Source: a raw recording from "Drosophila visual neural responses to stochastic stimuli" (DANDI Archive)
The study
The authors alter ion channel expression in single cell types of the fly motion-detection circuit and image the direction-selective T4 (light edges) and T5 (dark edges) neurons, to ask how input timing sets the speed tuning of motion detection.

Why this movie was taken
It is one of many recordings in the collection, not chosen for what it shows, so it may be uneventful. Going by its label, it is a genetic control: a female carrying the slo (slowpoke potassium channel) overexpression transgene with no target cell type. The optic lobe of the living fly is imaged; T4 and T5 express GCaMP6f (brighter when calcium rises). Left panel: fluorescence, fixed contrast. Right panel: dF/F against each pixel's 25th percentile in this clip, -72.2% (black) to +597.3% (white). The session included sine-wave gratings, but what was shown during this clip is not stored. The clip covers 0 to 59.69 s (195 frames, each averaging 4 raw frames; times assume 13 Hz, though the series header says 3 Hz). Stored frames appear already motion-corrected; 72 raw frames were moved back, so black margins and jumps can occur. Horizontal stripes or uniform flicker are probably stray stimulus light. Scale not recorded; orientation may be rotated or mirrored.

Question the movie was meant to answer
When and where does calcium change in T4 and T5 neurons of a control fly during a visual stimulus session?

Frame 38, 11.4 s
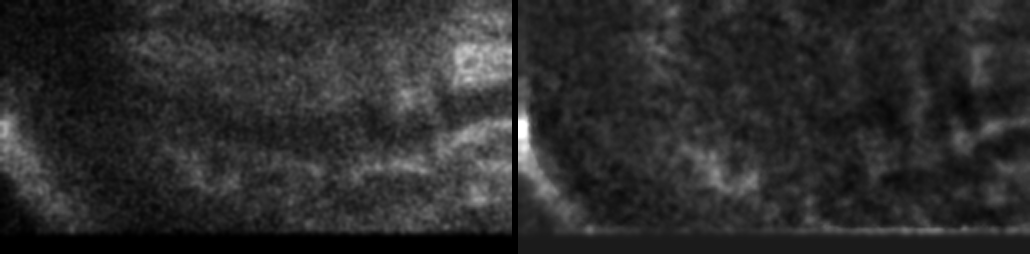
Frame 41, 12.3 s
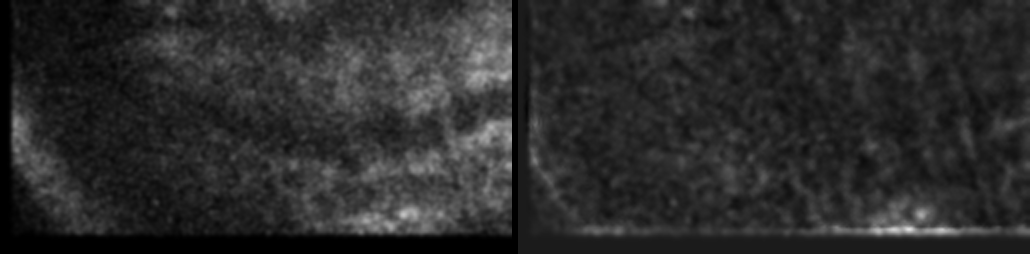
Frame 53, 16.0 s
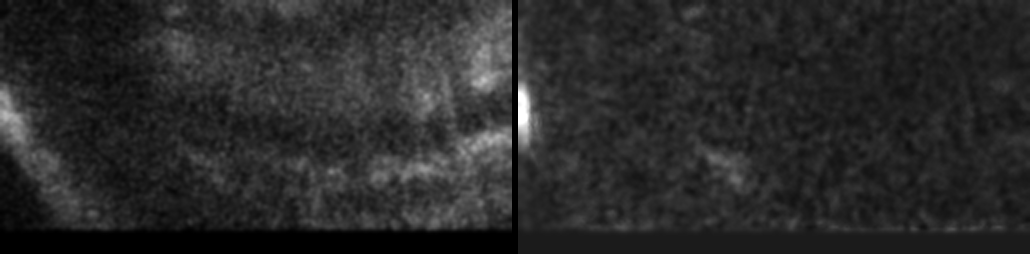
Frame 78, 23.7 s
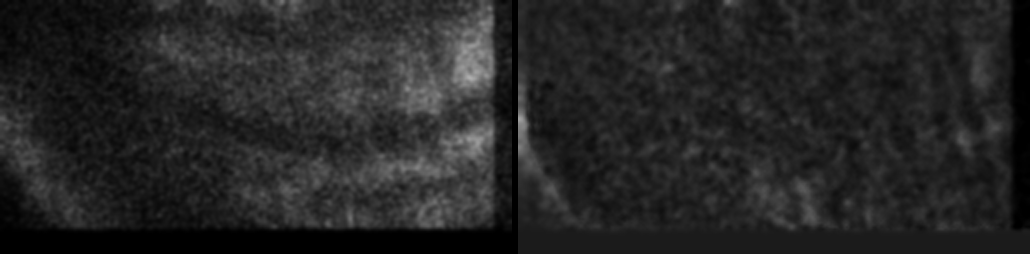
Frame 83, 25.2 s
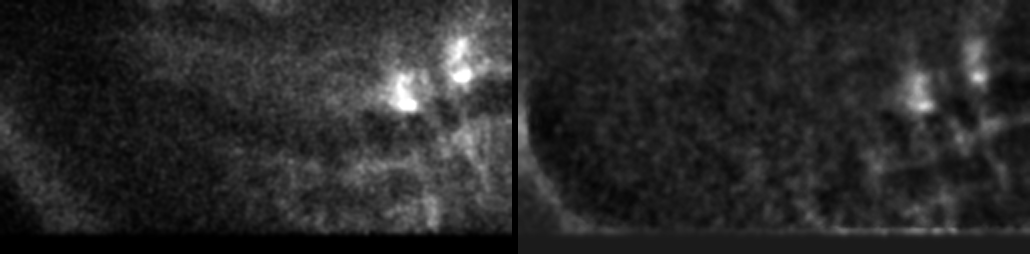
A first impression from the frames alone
The two travel directions may use different depths of the same band. Seen: the 12.3 s stretch of the front moving toward the cluster lies deep, beside the cropped border. At 34.5 s the intense strip of the opposite-moving front lies at nearly the same place along the band but clearly nearer the gap. The bottom border and the band outline are in similar positions in both frames. The second front, which shares the first one's direction, also has its lower-band activity deep (about 24 to 25.5 s). Established: T4/T5 axons sort into lobula plate layers by preferred direction, with opposite directions in neighbouring layers. Inference: the two depths could be adjacent direction layers. Against a clean split, a second patch lights near the cropped border at 34.5 s, and the gap-side strip lights at 25.8 to 27.1 s after the second front.

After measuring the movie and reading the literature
Opposite motion directions light different depths: textbook layers
In this fly's optic lobe, two calcium waves running one way along a band of nerve endings lit its deep part and one wave running the other way lit mainly its near edge, as expected if motion-sensing T4 and T5 cells send each direction of motion to its own layer.

T4 and T5 cells report local motion, and each directional subtype sends its axon to one of four lobula plate layers. A moving edge should draw a wave along the plate at the depth of its layer. The first reader suspected this from still frames.

What could not be tested comes first. The stimulus is not stored, there is no layer marker, and this clip has only three usable fronts. Direction tuning, layer identity and adjacency are therefore inferred. Two of four measured flies do not show the split clearly.

The observation is real. After registration (median correlation 0.970) and straightening, 2 of 2 rightward fronts run deep and 1 of 1 leftward front runs mainly along the gap side. At x=180-205 the near/deep peaks are 0.19/0.96, 0.27/0.68 and 1.84/0.38. In matched columns the rightward fronts agree to 0.1 px and differ from the leftward one by 12.8 px (9 of 11 columns) and 16.5 px (7 of 7). Inactive tissue stays within 1 px during all three fronts and keeps its quiet-frame pattern; a planted 5-row shift was recovered. Drift and averaging cannot make a 13 px step across the band. Small axial movement is not excluded.

The split is incomplete: a deep patch at x=205-225 answers both directions, the end of front 3 lies deep, and a gap-side strip lights after front 2.

Other flies: rec_15983109 repeats it fully, two rightward events deep and two leftward near, in every comparable column. rec_15982486 repeats the depth shift, but its travel directions are not all confirmed. rec_15982160 is mixed: events of the same direction differ as much as opposite ones. rec_15983204 does not show it. Redrawn gap lines did not change this. rec_15983391 moved too much. Activity timing matches this clip in three of five flies (r 0.44-0.51) and not in two (0.14, 0.23).

A left stripe brightens in events 1 and 3 but not 2 and 4, in 5 of 5 flies. If it holds dendrites of one contrast polarity, which is inferred, then in this clip depth follows direction, not polarity.

The best explanation is ordinary direction layering of T4/T5 terminals, about 85%. The nearest paper opened, PMC5582866, already shows one preferred direction per layer; PMC5047565 reports direction-specific sublayers. The source paper could not be opened. Nothing of substance is left as new.

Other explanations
1. Axon tracts or other arbors, not terminals, give one of the depths: about 6%. For: fibres cross the gap in frame 84, and the deep patch in front 3 may be one. Against: both depths carry ordered travelling fronts.
2. Contrast polarity, not direction, sets depth: about 4%. Against: fronts 1 and 2 differ in left-stripe response but share depth (0.1 px, main); the same holds in rec_15983109 (difference 4.5 px, much less than 13-18). For: in rec_15982160 same-direction events differ as much as opposite ones.
3. Axial movement exposing other tissue: about 3%. Only in-plane shifts were corrected. Against: the inactive pixels keep their pattern during the fronts (r 0.935-0.963; quiet median 0.955, 5th percentile 0.935).
4. Spontaneous waves or chance with only three fronts: about 2%. Against: shared timing with three flies and rec_15983109.
5. In-plane drift or registration: below 1%. Against: residual at most 1 px against a 13-16 px effect.
Averaging and excerpting: four-frame averaging blurs a moving front along the band and over time, not 13 px across it. The crop removes the deepest part, so deep centroids may be too shallow. The 60 s excerpt is why there are only three fronts.

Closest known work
PMC5582866 (opened), the nearest: GCaMP5 in T4 and T5 of all four lobula plate layers; neurons within a layer have almost identical preferred directions; layer 1 front-to-back, 2 back-to-front, 3 up, 4 down. Same: direction sets depth. Differs: its stimuli and layers are known; here the stimulus is unknown, the indicator is GCaMP6f and the signal is a travelling front. Left as new: nothing of substance. It cites Maisak et al. 2013 for the layer map; I searched but did not find or open that paper.
PMC5047565 (opened): gratings in four directions activate specific lobula plate sublayers. Same organisation, GCaMP5, known stimuli.
PMC10522332 (opened): sorts T4/T5 regions by light or dark edge response; no depth map in the passages read.
PMC5737883 (opened): states four directionally tuned layers; no depth test in the passages read.

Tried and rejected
In-plane motion as the cause: rejected, residual at most 1 px, with a planted-shift control. Visible axial change at the fronts: not found, though a small one cannot be excluded. Polarity as the cause: disfavoured by the left stripe, not excluded in rec_15982160. Spontaneous waves: disfavoured by shared timing with 3 of 5 flies. My first explanation of the two weak flies, poor gap lines, was tested with hand-drawn lines and three thresholds and did not hold. Late events in this clip give no front to test (event 4: 1 pixel above threshold; event 5: rho 0.25). rec_15983391 dropped for motion.

